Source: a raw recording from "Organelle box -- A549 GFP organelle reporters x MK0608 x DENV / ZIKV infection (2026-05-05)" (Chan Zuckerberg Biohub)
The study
Live human lung adenocarcinoma cells (A549), each well carrying one GFP organelle marker and one mCherry virus reporter, are filmed with or without dengue or Zika virus, and with MK-0608, an inhibitor of viral genome replication, or its solvent DMSO.

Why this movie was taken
It is one of 16 fields of the uninfected, drug-treated well (MK-0608, 30 µM), a control showing cells with drug but no virus. Companion wells with this marker are uninfected with DMSO (F2) and Zika-infected with DMSO (F4). Top left: GFP-TOMM20 (mitochondrial outer membrane), maximum projection that may not span the whole cell depth. Top right: label-free phase, one plane. Bottom left: mCherry pAL17, a Zika translocation sensor; from general knowledge, such sensors sit on the endoplasmic reticulum and enter the nucleus once cut by the viral protease. Bottom right: merge, GFP green, mCherry magenta. Spinning-disk confocal, 0.353 µm per pixel. Only 4 frames, at 0, 6, 12 and 18 h after the first; cells can move, divide or detach unseen between them. Time of drug addition is not given. Fixed contrast, gamma 0.7; brightest parts can saturate; no bleaching, drift or focus correction.

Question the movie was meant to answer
In uninfected cells given MK-0608, do mitochondria, cell shape and number, or the sensor's distribution change over 18 h, and if so how?

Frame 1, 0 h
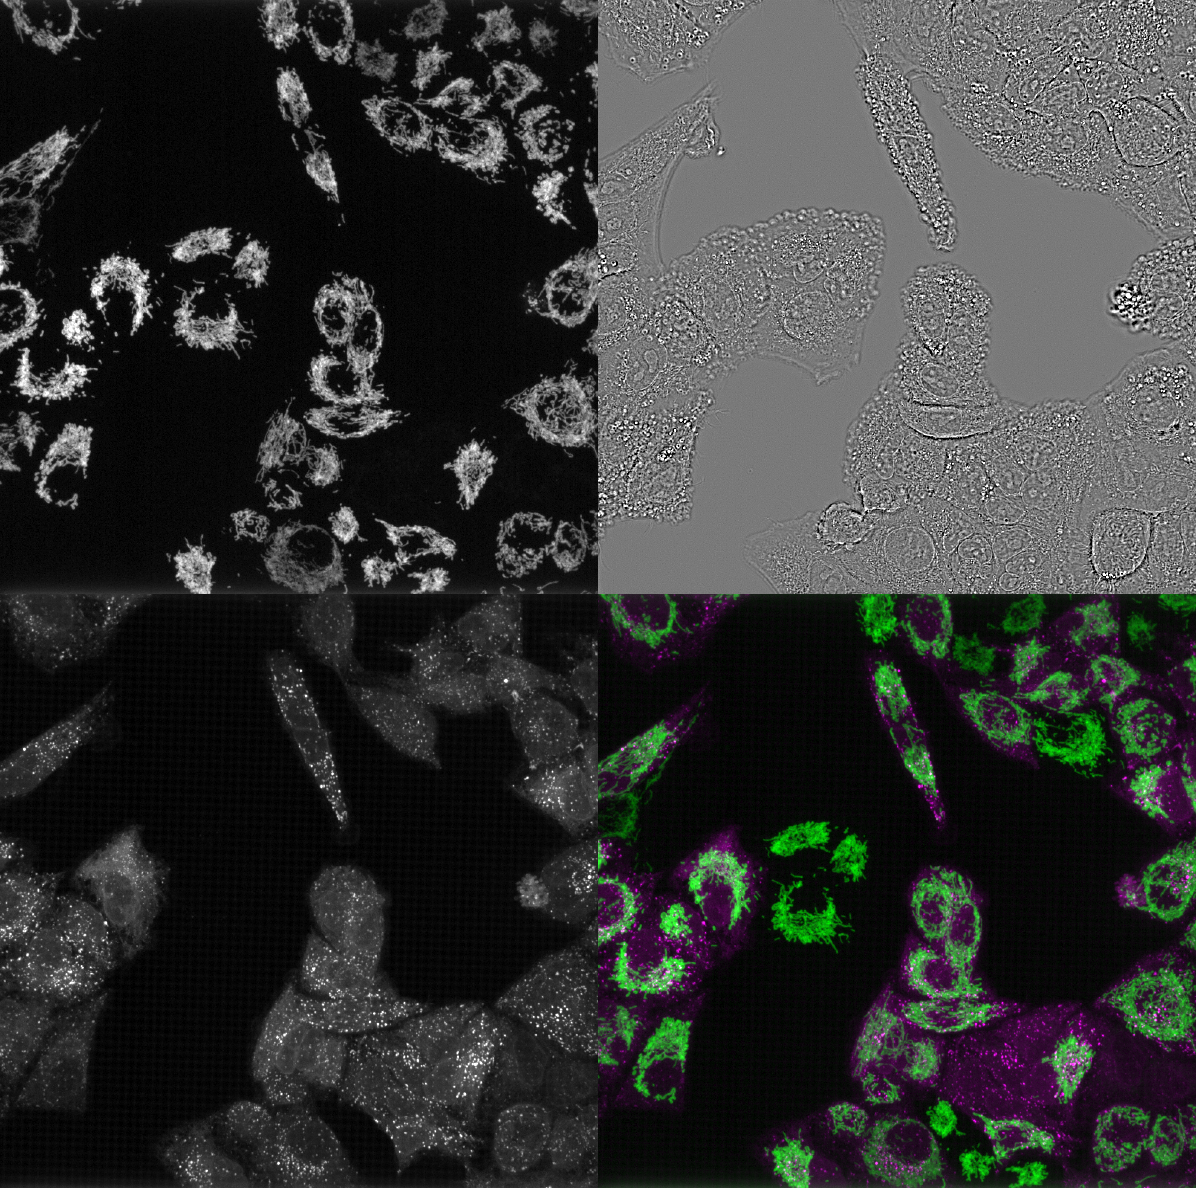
These are A549 lung epithelial cells, growing as flat, joined islands with open space, about 30% of the field, that they could still move or divide into. TOMM20 is part of the import complex on the mitochondrial outer membrane, so it traces the network's shape, which fusion, fission and transport along microtubules keep remodelling; it does not report respiration. MK-0608 is an adenosine analogue that blocks viral RNA synthesis (PMC4862633). Related 2'-C-methyl nucleotides can also be built into RNA by the mitochondrial RNA polymerase and stop it (PMC3499576), so mitochondria are a sensible place to look for side effects. Without virus there is no viral protease, and the sensor should stay uncut.

At this point most cells look healthy: they are spread, though many free margins are beaded, and their mitochondria form dense rings or crescents around dark nuclei. Tubules are short and crowded in the left island, longer and finer in the central one. A slender pair of cells, joined end to end, lies in the gap between islands. One compact cell in the left island already has clumped, rounded mitochondria. The bleb cluster beside a binucleate cell or cell pair at the right edge contains bright sensor and a little TOMM20, so it is cell material, probably from a dying cell. The sensor gives a diffuse cell-body signal plus bright puncta, with no general nuclear accumulation; the puncta are perhaps lysosomes or aggregates rather than plain ER. Sensor level varies widely, and the broad tip of the left island, where at least two nuclei are visible, has bright mitochondria but almost no sensor, so expression is uneven before any viral effect. With dosing time unknown, this is not necessarily a pre-drug baseline.

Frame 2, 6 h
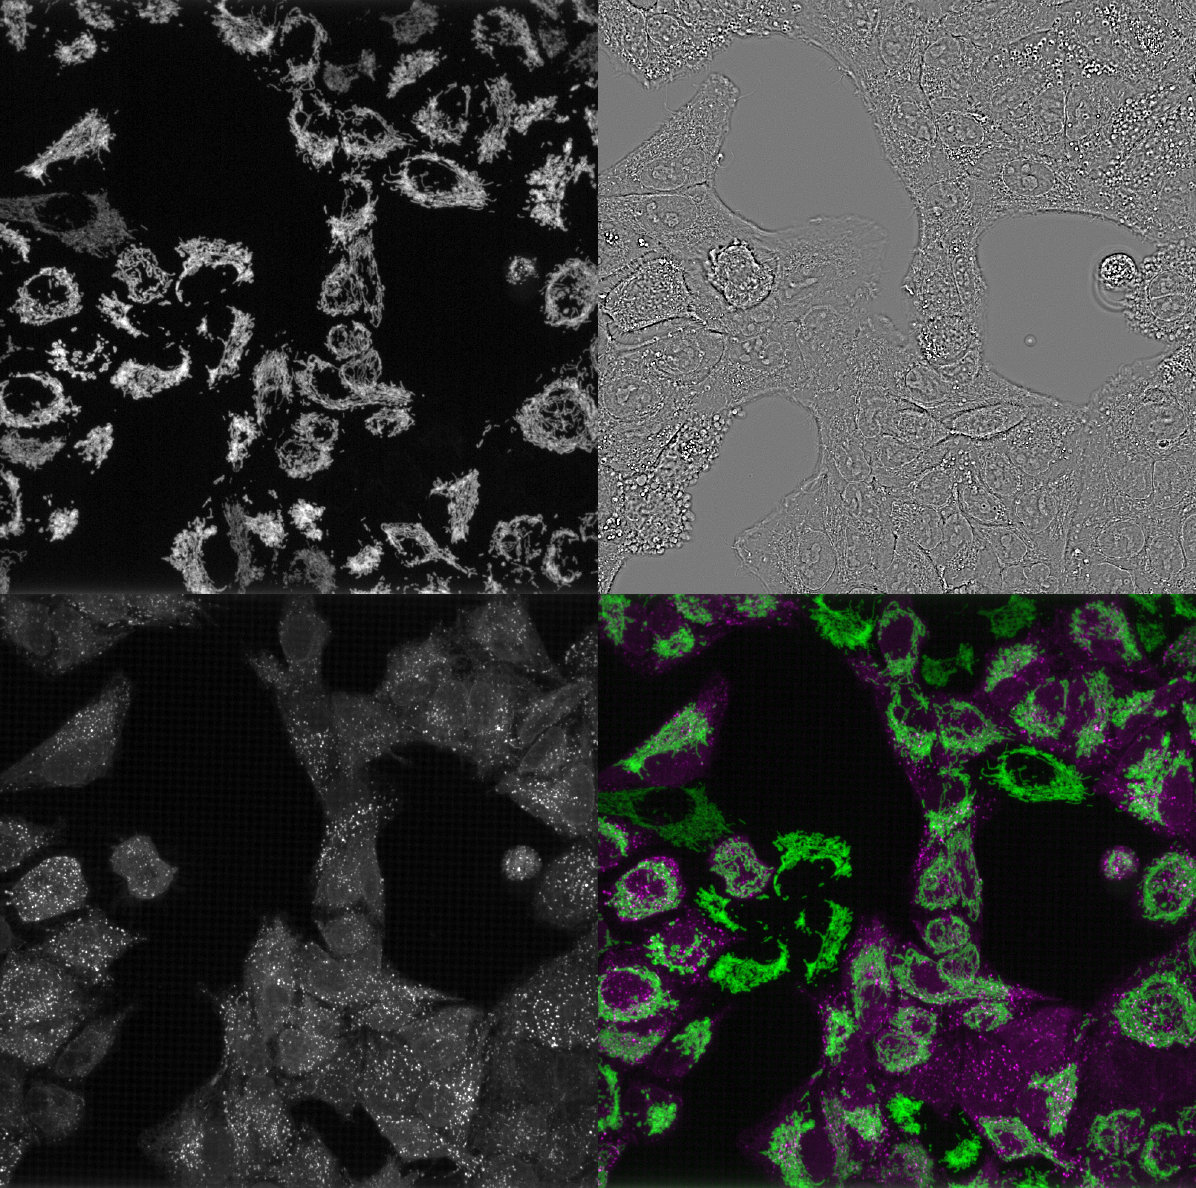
The cells have kept migrating and spreading, and the cell-free share of the field has fallen from about 30% to 19%. The gap between the upper and central islands is now crossed by a continuous column of joined cells, and the left island has flattened out to meet the centre. Many margins that were beaded at 0 h are now thin and smooth, as expected of cells with working actin-driven protrusion and adhesion, although some stay beaded. The slender pair of cells that lay in this gap probably helped build the bridge, but six hours is too long to trace it, and divisions could also have contributed.

TOMM20 networks remain mostly tubular and perinuclear, now stretched along the bridge cells. One cell in the left island has swollen, separate mitochondria beside normal neighbours. It is probably the compact cell whose mitochondria were already clumped and rounded at 0 h, now spread out with an intact nucleus, which suggests stress in one cell that predates this interval rather than a uniform drug effect. The bleb cluster at the right edge has given way to a round body about 13 µm across containing TOMM20 and sensor, probably a dying cell or fragment, while the cell it touched stays intact. A compact, rounded cell in the left island has mitochondrial tubules wrapped through its whole body and no visible nuclear outline, so it could be entering division, though loosening is possible. The sensor stays diffuse and punctate, without general nuclear accumulation, as expected without viral protease.

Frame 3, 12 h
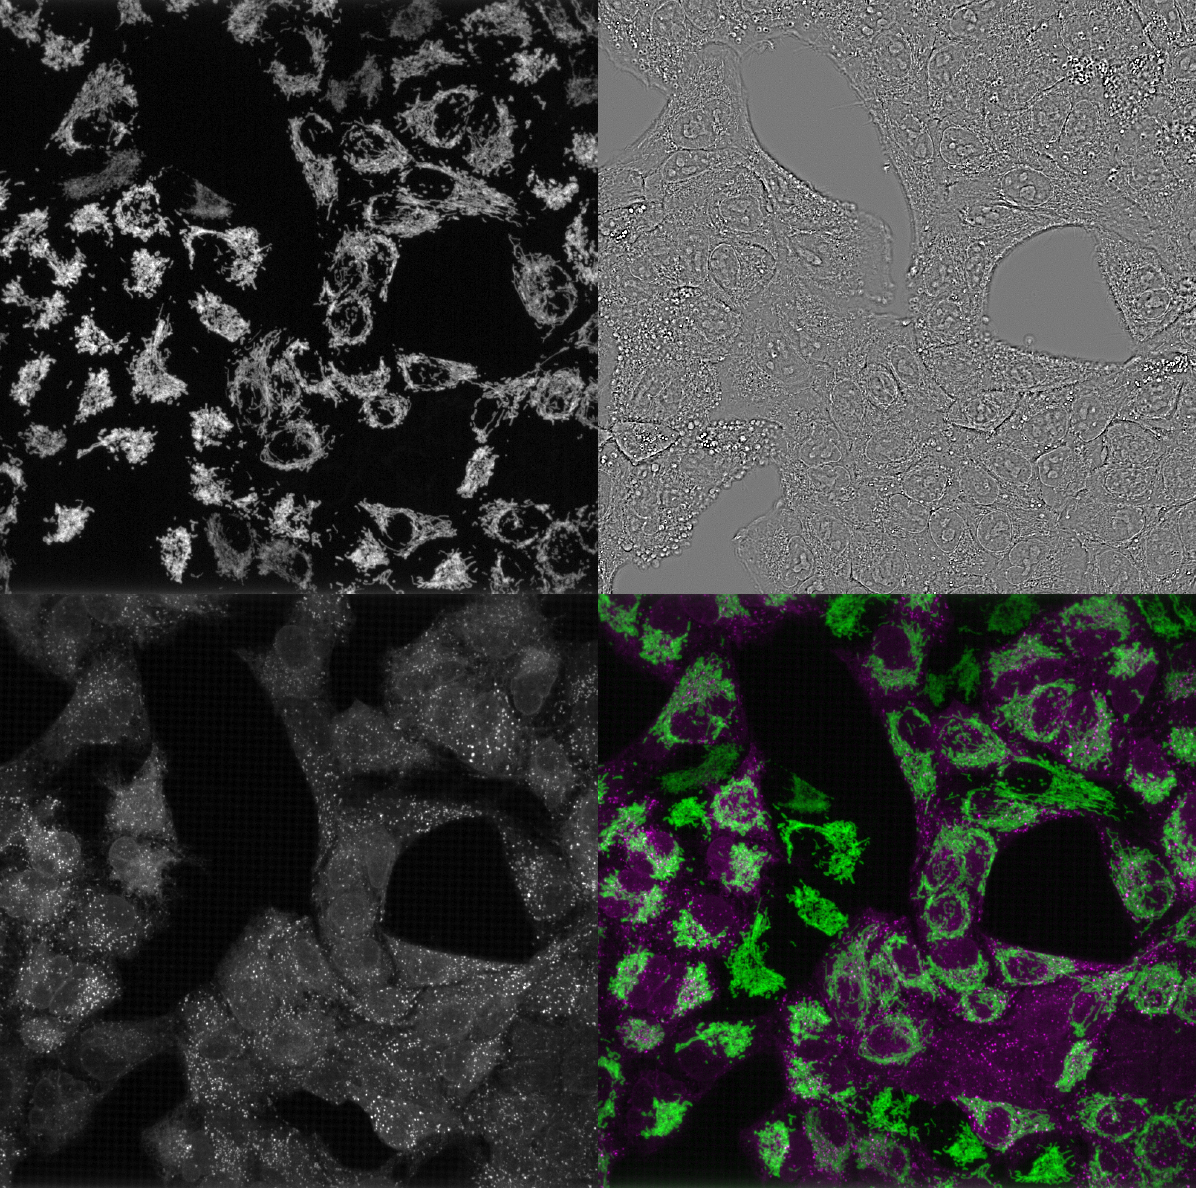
The sheet is closing its open spaces: cells have advanced into the gaps, the left island now joins its neighbours toward the top, and the cell-free share of the field has roughly halved, from about 19% to 10%. Migration and spreading probably drive this, with division adding cells. Where one compact, sensor-positive cell sat at 6 h, two sensor-positive cells, each with a visible nucleus, now lie among sensor-poor neighbours, favouring the division reading, though mitosis itself was not captured. The round body is gone, so it detached or was cleared, and the cell pair or binucleate cell beside it has spread along the gap.

In the left island more cells now gather their mitochondria into a compact patch of short tubules, often to one side of the nucleus, and fewer show open rings. Central cells under the same drug keep long filaments, but the two regions already differed in this way at 0 h, so most of the contrast is not new. Crowding, cell height or differences between subclones could explain it; similar patches occur in the companion DMSO wells, so the pattern does not need the drug. A cell with thick, rounded mitochondria still lies where the swollen one was at 6 h, with its nucleus intact, so that cell probably survived. The sensor remains diffuse and punctate; faint signal over a few nuclei may be overlying cytoplasm, and there is no general nuclear shift.

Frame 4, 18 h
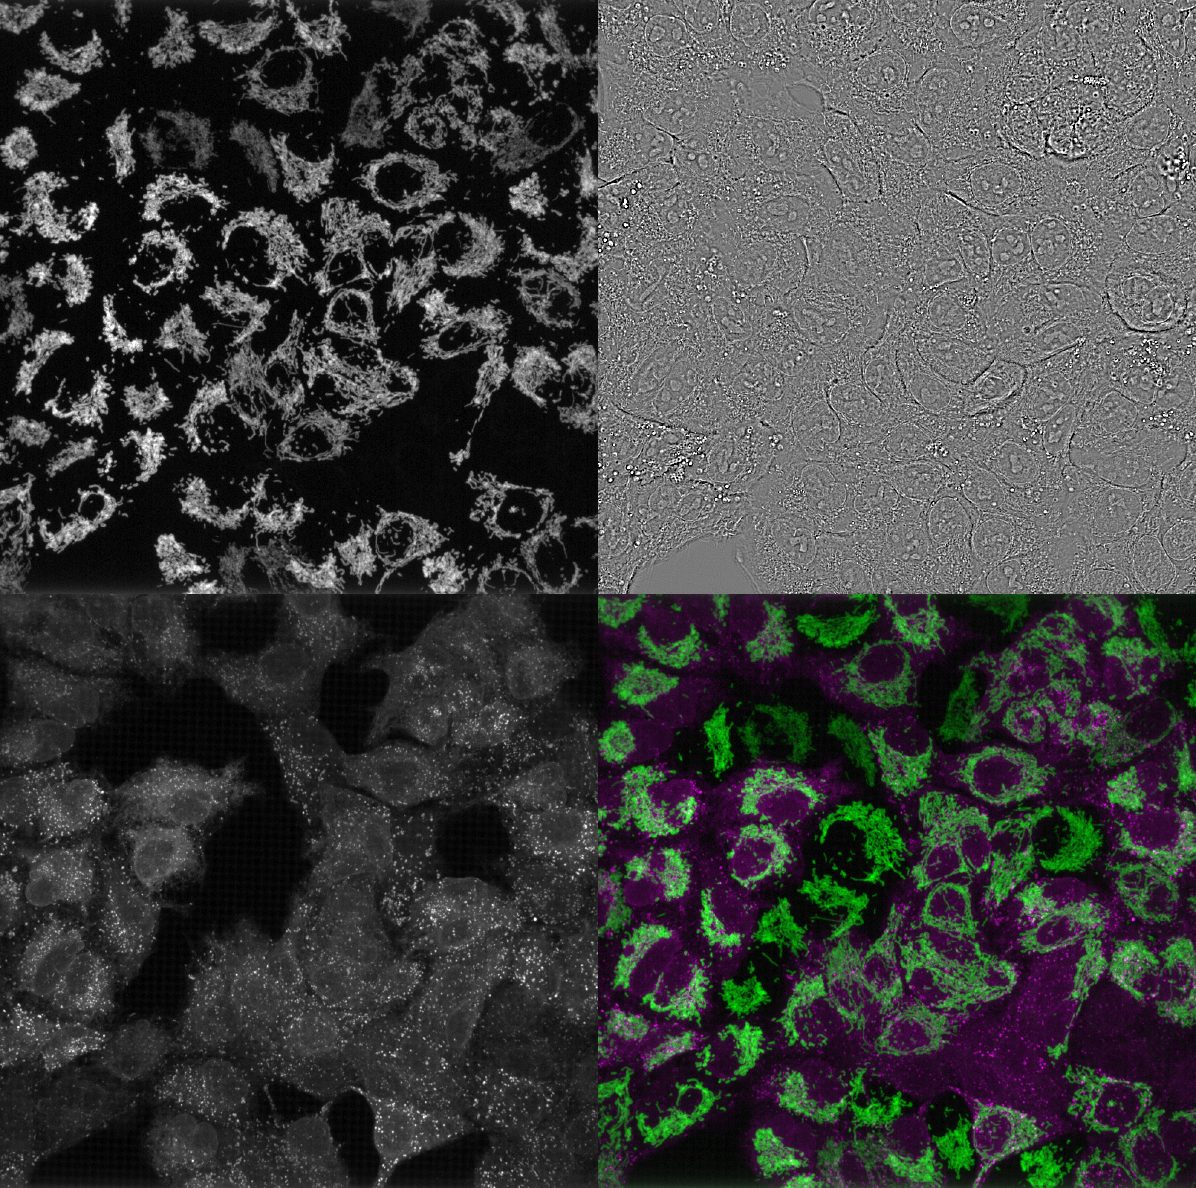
The sheet has nearly closed: both central gaps are now filled with cells, leaving mainly one opening at the lower left and a small slit near the top, together about 1% of the field. Several cells filling these gaps are sensor-poor, some bright and some dim for TOMM20, so a dark sensor area no longer means bare substrate. Migration and spreading, probably with some division, still work under the drug.

Some left-island mitochondria now form rings and crescents around nuclei again, while others remain compact patches beside them and central cells keep long filaments. The change since 12 h is modest and cells cannot be followed one by one, so it fits ordinary remodelling as cells flatten and shift. There is no progressive fragmentation or swelling across the field: small separate pieces make up about the same share of TOMM20 area as before, 7–8%. The probable successor of the cell with swollen mitochondria now has a thick crescent beside a normal-looking nucleus, so its stress seems not to have been lethal. A granular, vacuole-like cluster at the upper right, where granular material already lay at 6 and 12 h, may be locally stressed or piled-up cells.

The sensor remains diffuse and punctate. In the left-island cell with strong sensor inside its TOMM20 ring, the nuclear region is only about 0.8 times as bright as the cytoplasm around it, so this is a high-expressing cell rather than nuclear accumulation. Its neighbour shows the same pattern, as expected if the sensor is uncut.

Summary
A549 epithelial cells spread, migrate and adhere to one another until they cover the available surface, while fusion, fission and transport along microtubules keep reshaping their mitochondria. At 0 h the cells formed separate islands, many with beaded margins, and about 30% of the field was bare. By 6 h a column of cells bridged the upper and central islands and most margins had become thin and smooth. Bare area fell to about 19% at 6 h, 10% at 12 h and 1% at 18 h. Spreading and migration probably did most of this. One compact cell without a visible nucleus at 6 h was replaced by two similar sensor-positive cells at 12 h, so division probably contributed.

TOMM20 networks stayed largely tubular and perinuclear. Left-island cells had shorter, denser tubules than central cells from the start; they gathered more into compact patches at 12 h, and some formed rings and crescents again at 18 h. The sensor stayed diffuse and punctate, as expected without viral protease. Visible death was rare: one rounded body at 6 h was gone by 12 h.

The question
Under the drug, cells flattened and the gaps closed in all four frames. Distinct TOMM20 territories rose from about 60 to 85, an approximate count that misses TOMM20-poor cells and includes any cells moving in. Three DMSO fields behaved alike: their bare area fell from 27–50% to 5–27%, and their territories rose by roughly 40–70%. Mitochondria showed no field-wide fragmentation: small pieces held 6–8% of TOMM20 area throughout, within the 5–12% seen in DMSO, although this measure is poor at detecting swelling and single abnormal cells. Compact mitochondrial patches also occur in DMSO. The sensor showed no nuclear shift: even the strongest-looking left-island cell at 18 h had a nucleus dimmer than its cytoplasm, whereas in a Zika-infected DMSO field many nuclei brightened plainly by 12–18 h. So no overt effect of MK-0608 on shape, growth, mitochondrial form or sensor position is evident. One drug field compared with a few fields of one DMSO well, with dosing time unknown, cannot exclude a subtle effect, and respiration was not measured.

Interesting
1. Reporter expression is mosaic in both directions: some TOMM20-bright cells lack sensor, while a broad sensor-positive area of the central island, containing several nuclei, has little TOMM20 (all frames). Similar patches occur in DMSO wells, so the drug is not needed. The mosaicism is fairly certain; silencing or uneven transduction, inherited by neighbouring sister cells, is a guess. Sorting and regrowing single clones would test it.

2. One left-island cell had rounded, clumped mitochondria at 0 h and swollen, separate ones at 6 h; a cell in the same place had thicker, more connected mitochondria and a normal-looking nucleus at 12 and 18 h. It may have recovered by refusing swollen mitochondria into a network, though identity across six-hour gaps is only probable. My confidence is moderate to low. Filming every few minutes with a membrane-potential dye would test this.

3. The brightest sensor puncta dimmed by about a fifth from 0 to 18 h, and the beaded margins largely disappeared. Three DMSO fields dimmed by 13–37% and also began with beaded margins, so this is not a drug effect. Diffuse sensor signal did not fall, so bleaching alone fits poorly unless new sensor replaced what was lost. Cells may be recovering from handling and clearing aggregates. My confidence is low to moderate. A lysosome marker and a less-exposed field would test this.

